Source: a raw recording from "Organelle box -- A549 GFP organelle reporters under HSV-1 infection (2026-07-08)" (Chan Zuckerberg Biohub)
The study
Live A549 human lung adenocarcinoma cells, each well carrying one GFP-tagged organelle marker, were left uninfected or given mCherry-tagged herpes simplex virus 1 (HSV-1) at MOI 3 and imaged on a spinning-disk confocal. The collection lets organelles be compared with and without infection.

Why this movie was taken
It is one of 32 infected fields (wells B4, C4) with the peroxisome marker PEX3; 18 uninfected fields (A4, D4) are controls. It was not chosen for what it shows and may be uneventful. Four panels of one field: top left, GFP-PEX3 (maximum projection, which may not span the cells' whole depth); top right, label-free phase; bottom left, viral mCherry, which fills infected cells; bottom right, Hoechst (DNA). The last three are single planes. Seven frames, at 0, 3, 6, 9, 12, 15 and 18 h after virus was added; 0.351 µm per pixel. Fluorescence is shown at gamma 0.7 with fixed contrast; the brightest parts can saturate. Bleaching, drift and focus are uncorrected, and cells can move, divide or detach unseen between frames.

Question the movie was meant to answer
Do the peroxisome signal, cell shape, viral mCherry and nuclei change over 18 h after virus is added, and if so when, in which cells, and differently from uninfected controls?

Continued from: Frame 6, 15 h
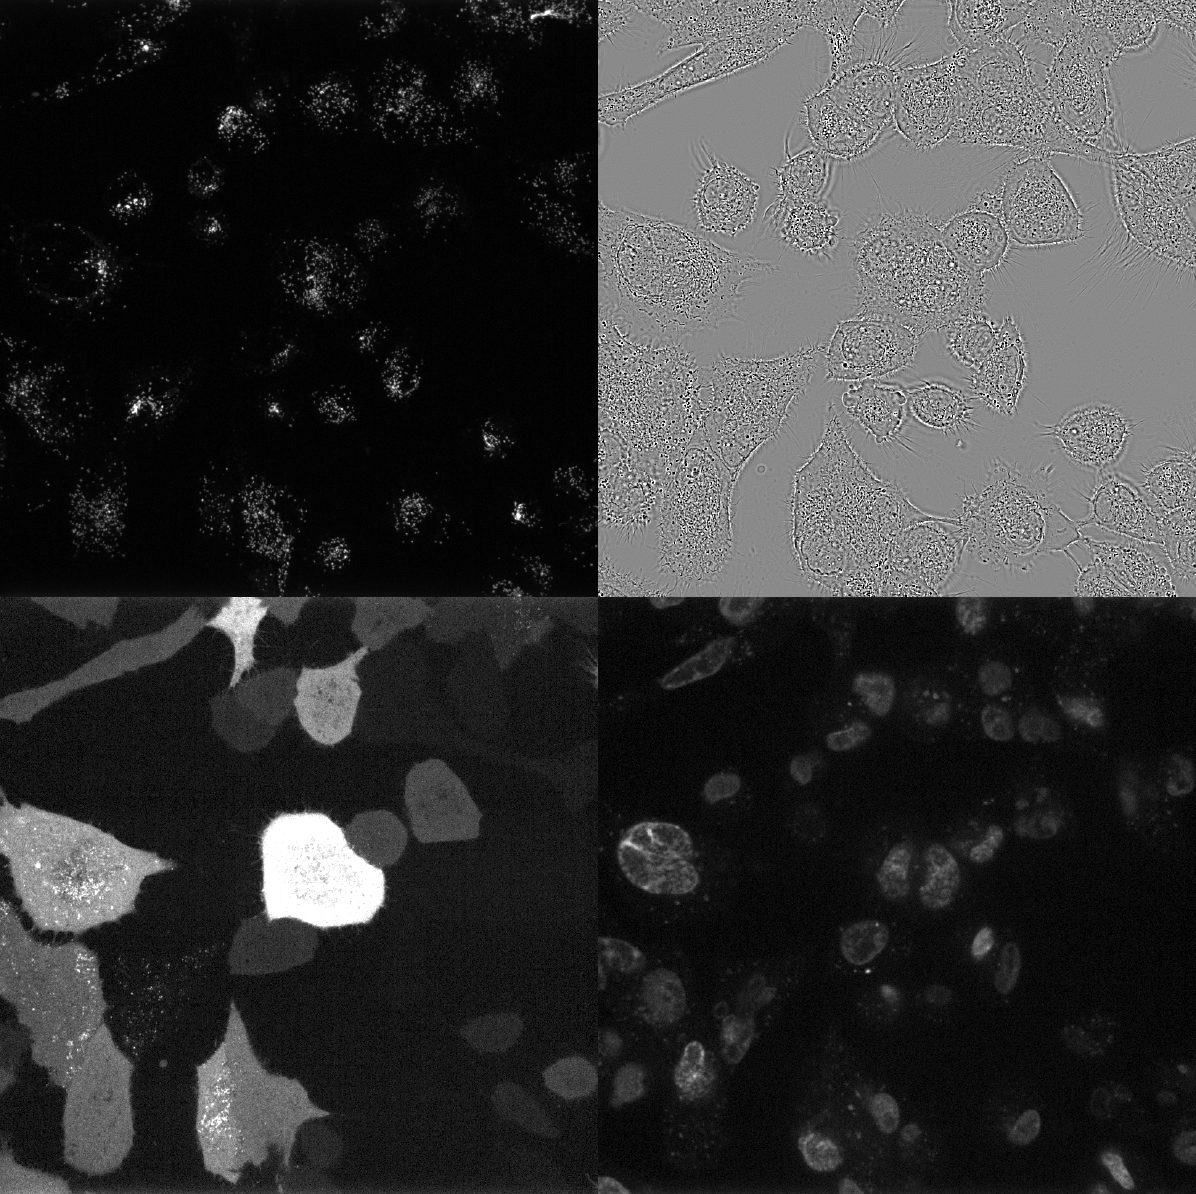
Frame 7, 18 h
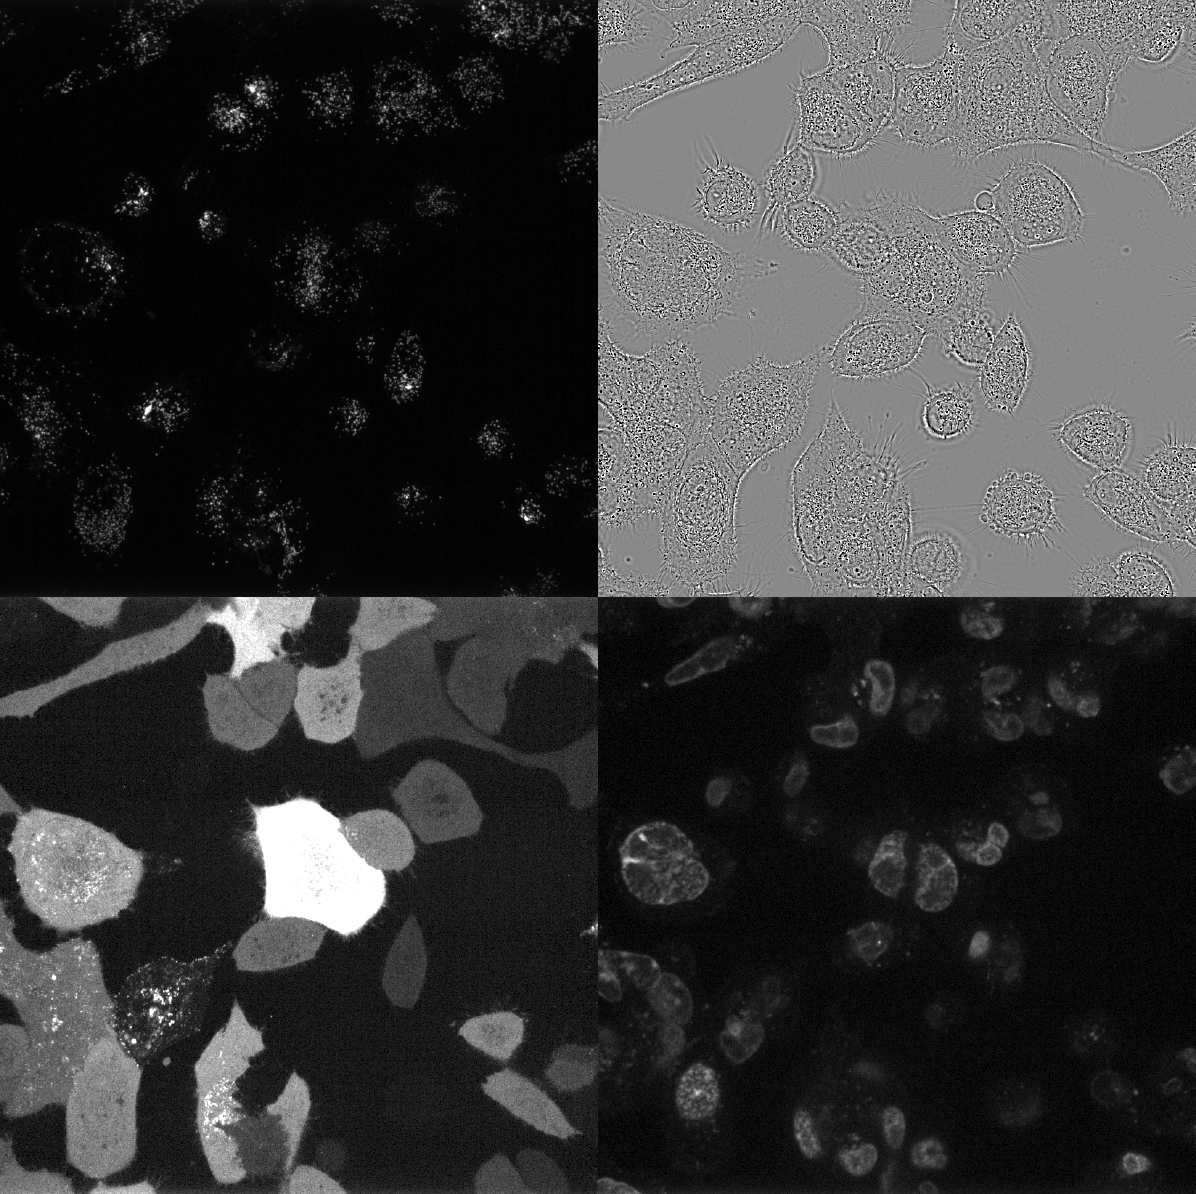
By 18 h most cells in the field express the viral reporter at some level, and infection remains asynchronous. Both cells touching the brightest one have strengthened, but so have separate cells across the gap, so contact spread is still not distinguishable from late primary expression.

The first positive cell has withdrawn its pointed tip and rounded in outline, leaving a punctate trail. Its nucleus has swollen further, to about 720 µm² in section, and its PEX3 ring is clearer, though the lateral cluster persists and part of the ring is continuous rather than peroxisome puncta. A second positive cell, whose nucleus has become a honeycomb of Hoechst-poor spaces, has peroxisomes around the nucleus too; since some uninfected cells also have perinuclear rings, displacement remains a suggestion. The brightest cell instead keeps its peroxisomes concentrated between its two nuclei, which now also show chromatin rims and Hoechst-poor spaces, as do several other reporter-positive nuclei. Nuclear remodelling is therefore widespread, while peroxisome placement varies.

The cell with puncta now has larger, brighter ones, some along its edge, and a weak diffuse signal, so uptake or surface binding and its own late expression are both possible; its peroxisomes stay clustered. Some reporter-negative cells have rounded, and nearly a third of the field is cell-free, whereas uninfected sheets are virtually closed by now, so contraction goes with exposure to infected cultures even where the reporter is silent.

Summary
A549 cells start as a nearly confluent sheet, with PEX3-marked peroxisomes mostly clustered beside the nucleus, some scattered or ringing it. Migration and an apparent division by 3 h rearrange cells before any viral reporter appears. HSV-1 must deliver its genome to the nucleus and express genes before mCherry can accumulate: one cell is clearly but weakly positive at 6 h, with two fainter at the field edge, several at 9 h, and most cells by 18 h. The first cell's nucleus develops Hoechst-poor spaces, clear at 9 h, and its area grows from about 420 µm² at 3 h to 720 µm² at 18 h as chromatin forms a rim, strands and mesh. This fits replication compartments displacing host chromatin and nuclear enlargement reported in other cells (PMC6832731), although no viral protein or DNA is marked in the nucleus here. By 15-18 h its PEX3 signal forms a ring around that nucleus while a lateral cluster persists; the brightest cell keeps its peroxisomes between its two nuclei. Cells retract from 9 h, and cell-free area rises from 5% to about 31% by 18 h, but many infected cells remain spread.

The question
Viral mCherry rises from 6 h, asynchronously, and stays absent in three uninfected fields (two wells). Nuclear remodelling is clear in the first cell at 9-18 h and visible in many positive nuclei by 18 h. Contraction also separates the conditions: two other infected fields, one in another well, also ended more open than they began, whereas uninfected sheets closed to under 1% cell-free. PEX3 signal per cell-covered area fell about 40% in all three infected fields but about 5% in controls, and detected puncta fell by 35-46% while controls gained puncta as cells filled the field. Bleaching alone cannot explain this. Rounded, taller cells whose puncta merge or leave the projection could, so true peroxisome loss is unproven; proliferation is not supported. Hoechst dims in controls too, by about 40%, so only part of its larger fall, over 60%, accompanies infection. Rings around nuclei occur in some uninfected cells, so position alone is not diagnostic.

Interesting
First, several cells that contracted or blebbed at 9 h, in the group beside the upper gap, remain reporter-negative at 18 h, while bright cells stay spread. Another infected field opened gaps at 6 h, before mCherry was detectable. Since uninfected fields did not retract under the same imaging, abortive or unreported infection, or bystander signalling, is likelier than imaging stress. Confidence in the pattern is high, its cause unknown; stain for ICP4 and cleaved caspase-3 and test inactivated virus.

Second, reporter brightness and nuclear remodelling are out of step: the first cell had large Hoechst-poor spaces at 9 h, while the second, brighter by 12 h, had only mottled nuclei then and clear rims by 18 h. Reporter output may depend on genome number or cell state rather than replication stage. Confidence is moderate, from few cells and single planes; image ICP8 or EdU-labelled viral DNA alongside mCherry.

Third, one cell gains mCherry puncta at 15-18 h with little diffuse reporter. Uninfected fields virtually lack such puncta, so they go with infection, but uptake and early expression remain open. Confidence is low to moderate; co-culture infected cells with marked uninfected recipients, label lysosomes and block endocytosis.

